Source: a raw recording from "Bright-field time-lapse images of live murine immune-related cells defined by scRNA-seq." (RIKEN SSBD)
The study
The depositors filmed single live mouse cells, then isolated each with an automated cell picker and assigned its type by single-cell RNA sequencing. One set covers three cell lines (T cell, leukemia, hematopoietic progenitor); the other covers primary blood CD4+ T, CD8+ T and B cells.

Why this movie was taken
It is one of many recordings collected to pair label-free images with sequencing-defined cell types, and was not chosen for any event. It shows one cell typed as leukemia line, apparently imaged in a mixture of the three lines (inferred from the file name). No treatment, stimulus or control is recorded; medium, temperature and substrate are unknown. Greyscale bright field, one focal plane, 20x objective; brightness is optical contrast and depends on focus, not a reporter. 30 frames, 1 min apart, 0 to 29 min. The field is 32 x 32 µm, enlarged 4x (0.08 µm per pixel as shown), with fixed contrast and no frames dropped or averaged. The crop appears re-centred on the cell in each frame, so travel cannot be measured; any other cell in view is of unknown type.

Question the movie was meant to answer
No specific question is stated for this movie; what shape, surface and internal contrast does this cell show over 29 min, and do they change?

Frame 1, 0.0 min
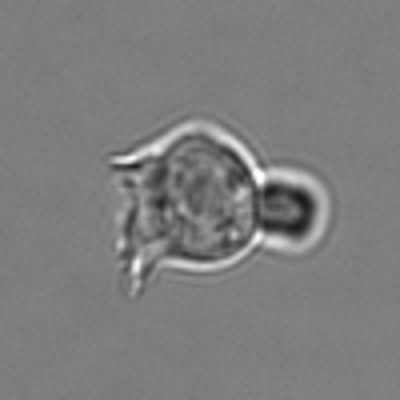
This leukemia-line cell is polarised, with a ragged, spread side opposite a smooth, rounded knob. Its main parts are a large nucleus, a thin rim of organelle-filled cytoplasm, and an actin-myosin cortex beneath the plasma membrane. In other motile leukocytes, actin polymerisation pushes out a thin front while myosin contraction squeezes the rear, sometimes into a knob-like uropod; where membrane detaches from the cortex, pressure can instead inflate a bleb.

Here the body is about 12 µm across. The mottled round region in its middle is probably the nucleus, and the grains beside it are probably vesicles or mitochondria. Folds and two pointed projections fringe the ragged side, which fits a ruffling lamella, although retracting tails could look similar. The knob, about 5 µm across, meets the body at a constricted neck and lacks its granular texture. It could be a uropod, a large bleb, or a small separate cell or fragment stuck to the surface; its heavy dark-and-bright edge suggests that it is thick or lies out of the focal plane.

With no stimulus recorded, the movie probes spontaneous behaviour: whether the fringe keeps remodelling, and whether the knob persists, retracts or separates. One frame cannot show direction of travel.

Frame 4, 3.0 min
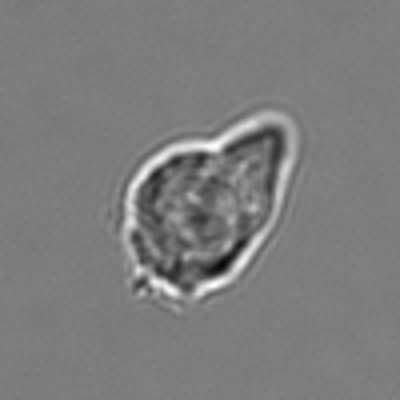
The leukemia cell is crawling with its ragged end in front while it switches rapidly between stretched and rounded forms. The faint fixed texture behind it slides past the cell, giving roughly 2 µm of travel in the first minute and about 14 and 17 µm in the next two, all toward the ragged side. In other leukocytes a thin actin-rich front leads and a uropod trails (PMC2808253), so the smooth knob is probably the rear and the ragged side a ruffling front.

The knob is part of the cell. By 1 min the neck has opened and the cell forms a spindle about 24 µm long, with grainy cytoplasm running into the smooth end, which argues against an attached cell or fragment. Cortical myosin probably moves cytoplasm between rear and body.

The ragged end shrinks from a broad knobbly mass to a pinched tuft at 2 min and a small remnant at 3 min. Since the cell keeps moving that way, this looks like a front folding up between bursts of spreading rather than a contracting tail. The smooth end is narrow and points in a new direction at 2 min; by 3 min it is a granule-filled cone, while the probable nucleus stays in the body. The rear probably swung as the cell steered, although a replacement protrusion is possible.

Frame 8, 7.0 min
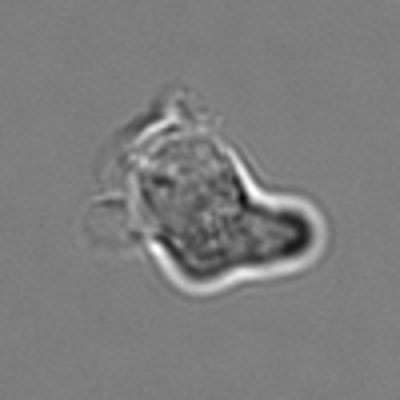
The cell travels about 9 to 15 µm each minute, led by a ragged pole that swells and collapses within a minute while a smooth, clear-tipped protrusion trails. The lobed ragged mass is large at 4 min, reduced to a tuft and a folded edge on a rounded body about 10 µm across at 5 min, and large again at 6 min. Movement continues through the collapsed state, so large spread lobes are not needed at every moment. The mass is blurred, so tilting could also hide or expose part of it, but repeated spreading and folding of a front fits the travel best.

The smooth cone narrows at 4 min into a knob that looks nearly granule-free at 5 and 6 min, as if cortical contraction had returned its cytoplasm to the body. By 7 min the smooth end is a blunt arm in a new place, with granular cytoplasm in its base, while thin folds and a faint, clear lobe fringe the opposite side. Both ends have shifted around the body, so the cell has probably turned its whole axis, though a new rear protrusion remains possible.

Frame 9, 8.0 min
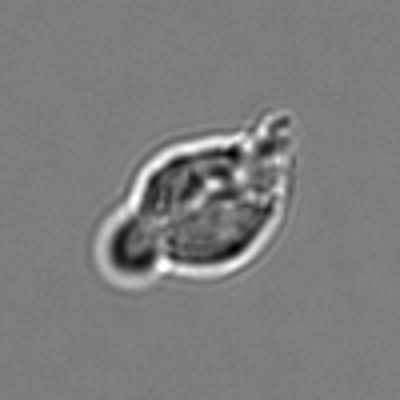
The cell has reversed its polarity within a minute: a compact body now carries its smooth knob on the side where the ragged fringe was, and a ragged tuft near the side where the arm was. The background texture suggests that the cell first moved about 16 µm toward the fringe seen at 7 min, although this is the least certain step so far. The former front therefore seems to have become the rear.

The knob, about 5 µm across, bulges close to where the faint, clear lobe lay. The lobe may have thickened into it as the arm was withdrawn, with myosin contraction pushing cytoplasm across, or the whole cell may have rotated by roughly half a turn; no internal landmark separates these.

The thin, low-contrast fringe has been replaced by a thick edge around most of the body, which suggests rounding up, though focus may contribute. Coarse folds or vesicles run from the tuft across half the body, beside a finely mottled region that is probably the nucleus. The knob is still mostly clear, and whether the cell now moves toward the tuft will show if that end leads.

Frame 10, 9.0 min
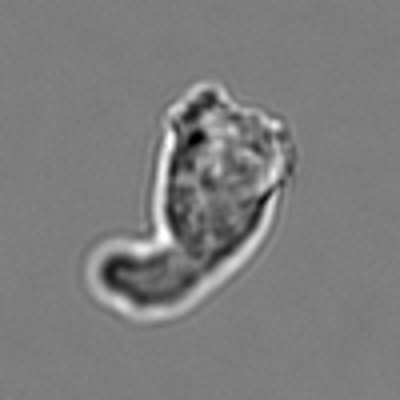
The cell now moves about 9 µm toward its new ragged pole, and the knob behind it is drawn out into a curved arm about 8 µm long and 5 µm wide. Travel has thus reversed together with the poles, which is strong evidence that the ragged pole leads and the smooth one trails. Simple drift in a steady current would not turn around in this way.

The neck has opened: on the outer side of the bend, arm and body share one continuous edge, and only a notch remains on the inner side. The body has narrowed and tapers toward the arm. The rear may be stretching because the front advances while the tip lags or holds on, and cortical contraction may also drive cytoplasm into it. A wedge of coarse granules reaches the arm's base, but the arm itself stays finely textured, so fluid may enter before the organelles or an actin network may exclude them.

The leading pole has broadened from a tuft into a lumpy cap, probably membrane being folded and spread again. The nucleus can no longer be distinguished from the coarse granules.

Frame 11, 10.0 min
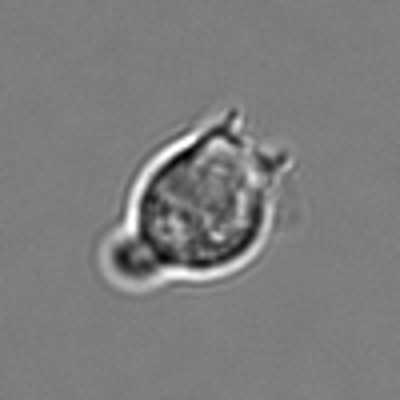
The cell has rounded up again within a minute while still moving about 5 µm toward its ragged side, and both ends have shrunk together. The curved rear arm is reduced to a knob about 4 µm across behind a restored neck, while the lumpy front cap has collapsed to two short, pointed tags on a body roughly 11 µm wide, with only a very faint veil beside them. Cortical tension probably rose over the whole surface, drawing the rear forward and gathering front membrane into the tags, which could also be fibres left by a shrinking adhesion.

Alternatively, the body flowed into the arm and the knob is a fresh bleb at its tip, but the forward travel argues against that. Coarse granules now lie between the neck and a finer-textured oval near the tags, probably the nucleus. Granules behind the nucleus fit a polarised leukocyte; in T cells, endo-lysosomes gather at the uropod (PMC13503823). Rotation could rearrange them too. The knob itself shows no clear granules, but it is blurred.

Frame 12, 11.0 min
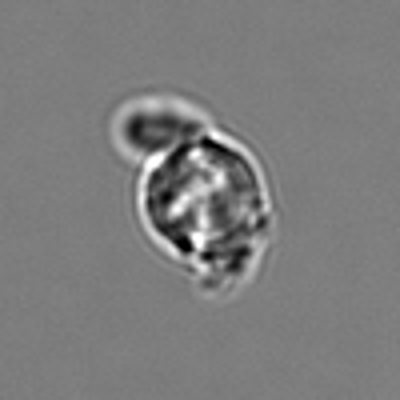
The leukemia cell has turned: the smooth protrusion and the ragged pole have both moved around the body in the same sense, by roughly a quarter turn or slightly more, and its travel has swung with them. In this minute it moved about 10 µm, nearly along the new axis and with the ragged pole leading. Polarity and direction therefore change together, which fits steering by the whole cell. Loose adhesion would let the body pivot, though one-minute sampling cannot exclude new protrusions.

The trailing knob has lengthened into a lobe about 6 µm long, bent sideways over a body that stays round, about 10 µm wide, probably under cortical tension. The lobe's soft outline suggests it lies out of focus, so part of the lengthening may be a change in viewing angle. It shows no clear granules. The two tags have given way to a lumpy, folded cap, and bright streaks now cross the body, which fits folds or organelles seen from a new side; the nucleus is no longer clearly outlined.

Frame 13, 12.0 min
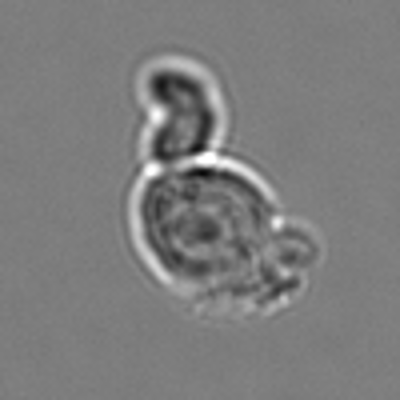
The leukemia cell has kept the same smooth arm and extended it while also opening a new lobe at the ragged pole. It moved about 4 to 5 µm toward that pole, so the arm trails and may be drawn out from behind. The arm, which lay bent sideways over the body, now stands outward about 8 µm, and its tip still hooks the same way, so this is probably one protrusion lifted or lengthened from its base rather than a replacement. Its sharper outline suggests that some of the gain comes from tilting into focus. It still shows no clear granules, so the cytoplasm is not visibly filling it. A bright edge now crosses most of its base, which could mean a tight neck or an overlapping attachment; that partly reopens the attached-cell option.

At the leading, ragged pole, a faint, rounded lobe about 4 µm across bulges beside spread folds, resembling a bleb, although an unfolding flap is possible. Fine texture around a darker centre, perhaps nucleus and nucleolus, replaces the bright streaks, but focus could explain that change.

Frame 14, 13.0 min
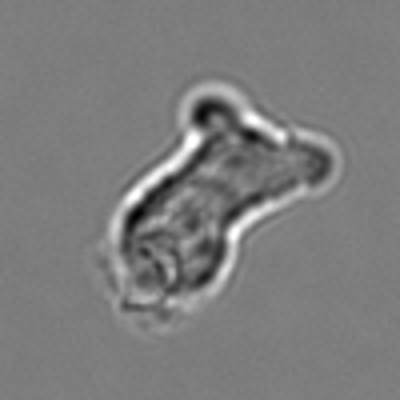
The leukemia cell has almost stopped travelling, about 3 µm in this minute and not along its axis, and has opened its neck so that body and trailing arm merge into one stretched shape. Continuous edges run from the body, narrowed to about 8 µm, into a broad smooth region about as wide, which again weakens the attached-cell option. That smooth end, the rear in earlier minutes, is now split into two lobes. Contraction of the body cortex probably drove cytoplasm backward through the widened base, with actin polymerisation possibly helping.

The short knob may be the old arm's tip and the longer, blunt lobe a new outgrowth, but the reverse is possible. A second lobe on the usual rear during a pause would fit briefly relaxed polarity. The lobed region is finely textured, while coarse folds or vesicles stay toward the ragged pole. A faint curved line between them could be the nuclear edge or old cortex.

At the ragged pole, the faint lobe is gone, leaving a thin, crumpled cap. Both ends shifted in the same sense, so turning may also contribute.

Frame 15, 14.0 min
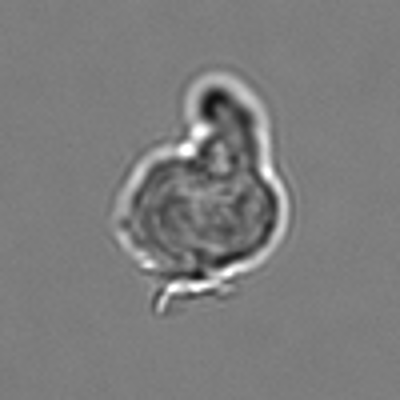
The leukemia cell has resumed travel, about 8 µm toward its ragged pole, while its two-lobed rear resolves to a single arm and the body re-rounds. The surviving arm, about 8 µm long, has a tip in nearly the same place relative to the body as the short knob, so that knob is probably the lasting rear and the longer lobe was withdrawn. Turning of the cell or fusion of the lobes could give the same view.

The body has widened from about 8 to 12 µm, which fits cytoplasm returning from the lost lobe as cortical tension rounds the cell. Return of one rear and renewed travel in the same minute suggests that polarity has been restored. Arm and body share one continuous edge on one side, with a sharp notch opposite. A vesicle-like cluster of grains sits at the arm's base, but the arm beyond stays smooth, so organelle entry remains limited. The fine texture filling the body is probably mostly nucleus.

At the ragged pole, the crumpled cap has narrowed to a thin, sharp strand lying across the leading side, probably folded front membrane.

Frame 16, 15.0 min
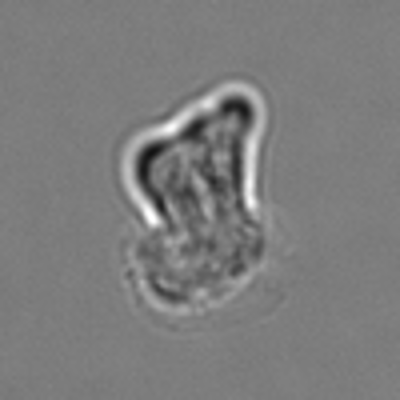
The leukemia cell advances about 7 µm straight toward its ragged pole, which has flattened into a broad, thin lobe, while the smooth trailing end stays thick. The strand is gone. In its place, a granular region about 11 µm wide has a weak edge and a fainter veil reaching roughly 2 µm beyond it. The heavy outline stops abruptly on both sides of a narrowed waist, which suggests a real drop in thickness, although tilt or focus may contribute.

Adhesion and branched actin polymerisation probably spread this leading pole, with granular cytoplasm following; unfolding of a pressurised bleb is the main alternative. The thin sheet in front and thick knob behind match the layout of other migrating leukocytes, with the strand and tags of earlier minutes as the front's collapsed state. The smooth arm has shortened into a tapered wedge with a blunt tip, and long streaks now run toward the thin lobe, fitting organelles or folds drawn along the axis of travel.

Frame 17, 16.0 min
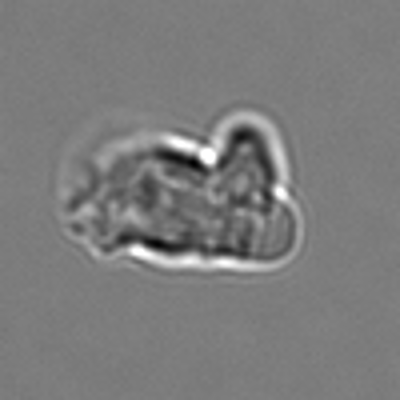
The leukemia cell has turned sideways, moving about 9 µm toward an end with crumpled membrane and a faint, blurred veil, while a clear, rounded lobe opens near the trailing knob. The broad thin lobe of a minute ago no longer appears in its former place; the veiled, crumpled end is probably the same front, re-aimed as the cell turned. The body has stretched to about 19 µm behind it.

The clear lobe, about 6 µm wide and 3 µm deep, has a thin smooth edge and almost no grains, and granular cytoplasm stops sharply at its base. This is the strongest bleb candidate so far: pressure probably lifted membrane from a weak patch of cortex, admitting fluid before organelles. It points away from the direction of travel, so if it is a bleb it belongs to the contractile rear and does not lead the cell; an actin-rich pseudopod that failed to win remains possible. The thick knob lies beside it, across a sharp notch, and is probably the old arm, although a shoulder of the turning body could look similar.

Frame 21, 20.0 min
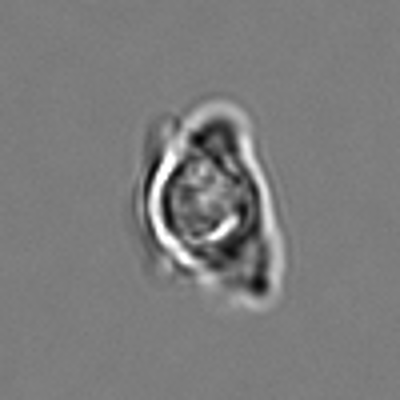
The leukemia cell keeps one polarity for about three minutes and crawls with its thin, ragged pole in front, then collapses that pole. It moved about 2 µm in the first of these minutes, then about 7, 13 and 7 µm, broadly toward the ragged side. The clear lobe was no longer distinct by 17 min, so it was transient, as a bleb would be, though no filling was caught. The thick knob persisted at the rear through 19 min, consistent with a uropod, while the ragged pole lengthened by 18 min into a flat extension about 8 µm long and split by 19 min into two streaked lobes. Actin polymerisation probably spread this sheet, and its growth coincides with the faster travel.

By 20 min the cell is compact, with a shortened knob, a blunt point at the other end and only a faint fringe along one flank. Contraction or lost adhesion probably withdrew the sheet, but turning could have placed it edge-on or beneath the body. The mottled oval inside may be the nucleus; the bright arc beside it could be its edge or a deep fold.

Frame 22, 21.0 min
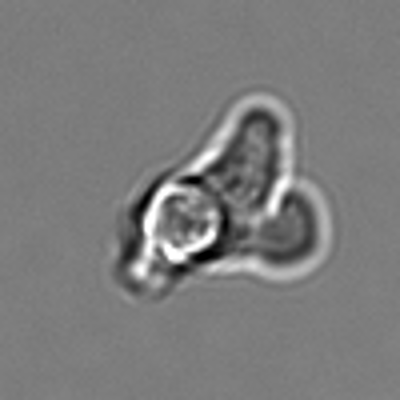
The leukemia cell carries two diverging smooth protrusions while the thick part of its body shrinks, and it has moved about 12 µm in this minute, its fastest pace since 19 min. One protrusion is an arm about 8 µm long that holds mottled, granular cytoplasm along much of its length and points away from the travel, so it is probably the persistent rear. Beside it, across a sharp cleft, is a round lobe about 6 µm wide that is almost free of grains. Contraction around the body probably squeezed cytoplasm into both. The clear lobe fits a young bleb that fluid has entered before organelles, although an actin-filled lobe could exclude them too.

The arm may be the former knob and the lobe the former blunt point, with the flank fringe gathered into the ragged tag opposite; turning or new outgrowths could look similar. Travel ran between lobe and tag, so neither clearly led.

The bright arc now appears as part of a nearly complete ring about 6 µm across with a mottled interior, which makes a simple fold less likely. It could be the nucleus, but so strong an edge would also fit a rounded, thick part of the cell standing above the focal plane, or a separate body overlying or inside the cell.

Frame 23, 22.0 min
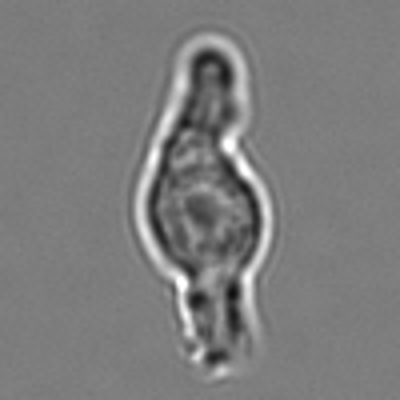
The leukemia cell has pulled into a single axis about 27 µm long, the longest form so far, with a smooth arm behind, a swollen body and a narrow, streaked, ragged front. It moved about 10 µm while doing so, heading nearer to where the clear lobe bulged than to the ragged tag. The lobe is gone as a separate bulge, yet a notch remains at the arm's base on the side where the cleft lay. Cytoplasm and nucleus may have flowed into the lobe, making it the new body flank, with the shrunken old body becoming the 6 µm-wide ragged end. Simple retraction of the lobe and turning of the axis would look similar.

That ragged end now lies ahead on the axis, so it is more likely the front re-extending than a tail being dragged, although adhesion could hold it narrow and taut. The bright ring has vanished, so I favour a thick, rounded part of the cell seen steeply tilted over a separate body; settling flat would also add apparent length. The body, about 10 µm wide, probably bulges around the stiff nucleus, with the dark centre perhaps a nucleolus.

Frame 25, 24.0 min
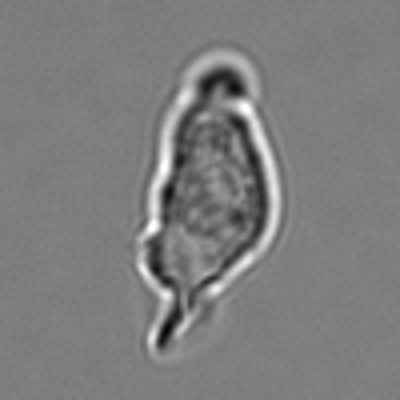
The leukemia cell surged about 17 µm toward its ragged pole in the first of these two minutes, opened that pole into a broad, thin sheet, and then slowed to about 5 µm as it folded the sheet away; the smooth pole stayed behind throughout. At 23 min the narrow ragged end had given way to a fringed fan about 14 µm wide, with a weak edge that suggests little thickness. Actin polymerisation probably extended the fan as a leading sheet, and the straight 7 µm ridge across it may be a membrane fold or a taut fibre.

By 24 min contraction or lost adhesion has probably furled the fan into a spike about 5 µm long with a faint veil beside it, although tilting could hide a sheet. The body has lengthened to about 15 µm. Its granules stop short of the spike, leaving a clearer zone at the front that could be actin-rich or newly fluid-filled.

Meanwhile the long arm shortened to a knob on the same axis, as a uropod would when the rear catches up after an advance. Its identity is inferred from position and behaviour, since no marker is present.

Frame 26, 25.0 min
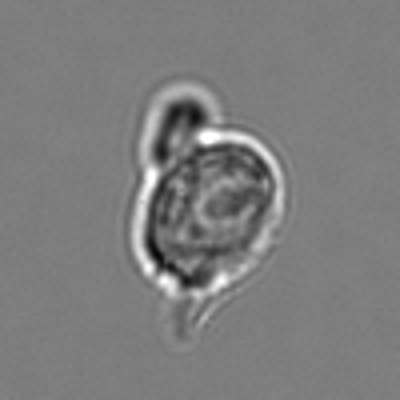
The leukemia cell has moved about 15 µm along its axis toward the ragged pole and rounded up within the same minute, keeping its two poles. The body has shortened from about 15 to 12 µm and widened slightly, and the clearer zone near the front is now mostly closed, with only a narrow strip left. The body has probably moved up into that zone as the cortex contracted, so the zone was a brief state of the front, whether actin-rich or fluid-filled.

The trailing smooth knob has lengthened to about 6 µm and shifted to one shoulder. Cytoplasm displaced from the body may have inflated it, although tilting could expose more of it. It still shows no clear granules behind its heavy, blurred edge.

The dense leading spike has faded to a faint strip and a thin fibre, and the adjoining flank now has a weak, scalloped edge. This fits furled membrane flattening out again, perhaps restarting a sheet, though defocus could contribute.

Inside, a pale curved band surrounds a darker centre about 3 µm across, perhaps a nucleolus or nuclear indentation, with granules crowded toward the opposite side.

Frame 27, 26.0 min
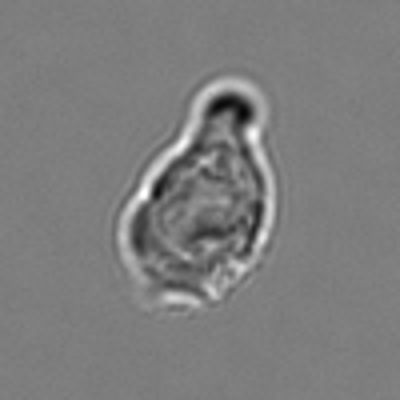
The leukemia cell has moved about 8 µm further toward its ragged pole, reopened the neck between body and trailing knob, and become pear-shaped, about 18 µm long. The knob has moved from one shoulder back toward the cell's long axis, while the ragged pole has stayed nearly opposite, so local remodelling explains this better than simple in-plane rolling. The rear may be straightening behind the moving body, with cytoplasm passing through the widened neck under cortical contraction; granules reach its base, but the knob still shows none.

On the flank near the ragged pole, a smooth bulge about 6 µm long has appeared beyond a sharp notch. Its nearly grain-free crescent, outside a curved inner boundary, fits a shallow bleb, although an actin-filled swelling would look similar. That boundary may be the nuclear edge.

The leading strip and fibre are gone, replaced by a short curved ridge and a crumpled patch at the ragged pole. Slack membrane has probably refolded there, so the sheet I thought might be restarting at 25 min is not seen, unless tilting hides it. Travel continues without a visible broad sheet, perhaps with the flank bulge contributing.

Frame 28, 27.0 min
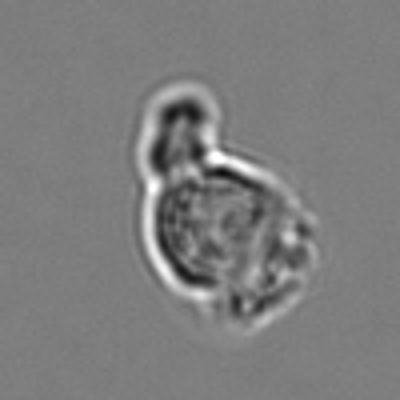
The leukemia cell has moved about 9 µm with its ragged pole leading, drawn in its neck again and spread that pole, separating a smooth rear arm, a rounded body and a thin, folded front lobe. The arm has lengthened to about 7 µm behind a sharp inner notch, while the body has rounded to about 10 µm. Cortical contraction probably squeezed fluid into the arm; coarse granules stop near its base.

In front, the crumpled patch has opened into a weak-edged, coarsely textured lobe about 10 µm wide, with a faint veil along one side. Actin-driven spreading would fit, as would unfolding of slack membrane. The sheet I judged absent at 26 min may therefore have been only folded or tilted.

The flank bulge is no longer distinct, so it was brief, as a bleb would be, though it may have merged into the spreading lobe. Both poles have swung in the same sense by at least 30°, so the body probably also turned, although the direction of travel has changed little. The finely mottled body interior is probably nucleus, flanked by granular cytoplasm.

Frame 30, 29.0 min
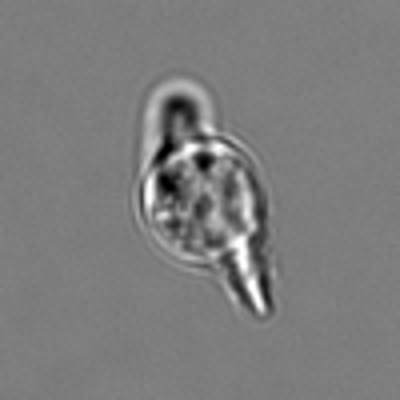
The leukemia cell has kept crawling with its ragged pole in front, about 14 and then 7 µm, passing through a filled, single-bodied form and ending rounded, with its smooth arm behind and its ragged pole drawn into a spike. At 28 min the neck was wide open, granular texture ran into the arm's base and the thin lobe had collapsed to a lacy tuft. By 29 min the body is a sphere about 10 µm across and the arm is a blunt stub. Cortical contraction probably returned cytoplasm to the body as the rear caught up. The spike, about 6 µm long with a straight bright core, fits furled front membrane or a taut fibre, although a tilted sheet seen edge-on could look similar.

The body's edge contrast has changed while the arm's has not, so they probably lie at different heights. That supports tilting and loose adhesion, and makes the internal change from fine mottling to coarse dark patches unreliable.

Across 29 min, both poles recur while their shapes rarely last more than a few minutes. The ragged pole leads in most minutes and the smooth one trails, so a ruffling front and a uropod-like rear are now the best reading, still without molecular proof.

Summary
This leukemia-line cell crawls persistently, with a ragged, thin pole in front and a smooth, thick knob or arm behind, while it repeatedly remodels its shape. The view follows the cell, but the faint fixed texture behind it slides past and so reports travel: about 10 µm per minute on average, from 2 to 17, and roughly 200 µm from start to end. Travel lay within 60° of the line toward the ragged pole in at least 25 of 29 minutes. Actin polymerisation probably spreads the front, and cortical actomyosin contraction probably rounds the body and moves cytoplasm through the rear; neither was labelled.

The knob was necked at 0 min, merged with a spindle by 1 min, and was necked again at 8 min, when the poles swapped sides. Travel reversed with them between 8 and 9 min, then turned again at 11 min. After a near pause at 13 min, when the smooth end split into two lobes, the cell resumed. Its front flattened at 15 min, spread at 18–19 min and fanned out at 23 min, collapsing after each episode while travel continued. A clear, bleb-like lobe appeared near the rear at 16 min and another at 21 min. The cell reached about 27 µm at 22 min, then ended at 29 min as a 10 µm sphere with a rear stub and a front spike. Turning or tilting probably caused some apparent shape changes.

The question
The movie answers the question clearly for outline and partly for surface and internal contrast. Shape changes within single minutes, from necked and compact (0, 10 min) to flattened in front (15 min), elongated (22 min) and spherical with two projections (29 min). The surface stays divided into a smooth pole and a ragged one, which varies among tags, folds, sheets and a spike. Coarse granules stay mostly in the body, although granular cytoplasm sometimes enters the smooth end (3, 21, 28 min). Internal texture also changes, but focus and tilt prevent a secure reading of nuclear or organelle change. Three other leukemia-line cells recorded the same way moved only about 1 to 2 µm per minute, so this cell should not be taken as typical of the line.

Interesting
1. The ragged pole leads and the smooth pole trails. This matches the thin actin-rich front and uropod of other migrating leukocytes (PMC2808253), and some chronic lymphocytic leukemia cells also polarise without added stimulus (PMC7010256). I am fairly sure of the order of the poles, because travel reversed and turned when they did (8–11 min). Later travel ran mostly one way, and a T-line cell on the same plate moved more slowly in the same general direction, so a current may add to it. Uncropped tracking beside inert beads, with live actin and myosin markers and staining for uropod proteins such as phosphorylated ERM, would test this.

2. The front repeatedly opens and furls, yet the cell keeps moving. The thin lobe at 15 min, the fan at 23 min and the spike at 29 min suggest a reserve of folded membrane that actin spreads and contraction or lost adhesion gathers. Confidence is moderate, because tilting could hide a sheet. Volumetric membrane imaging, adhesion-contact imaging and Arp2/3 inhibition would help.

3. The cell may advance by moving cytoplasm around a stiff nucleus. At 22 min the body bulges between two narrower ends, and by 23 min the rear arm has shortened as the cell surges forward. Nuclear position is uncertain, so confidence is low. A live DNA dye with organelle labels would show what moves; myosin inhibition would test whether contraction drives it, with 3D volume measurements separating flow from tilt.

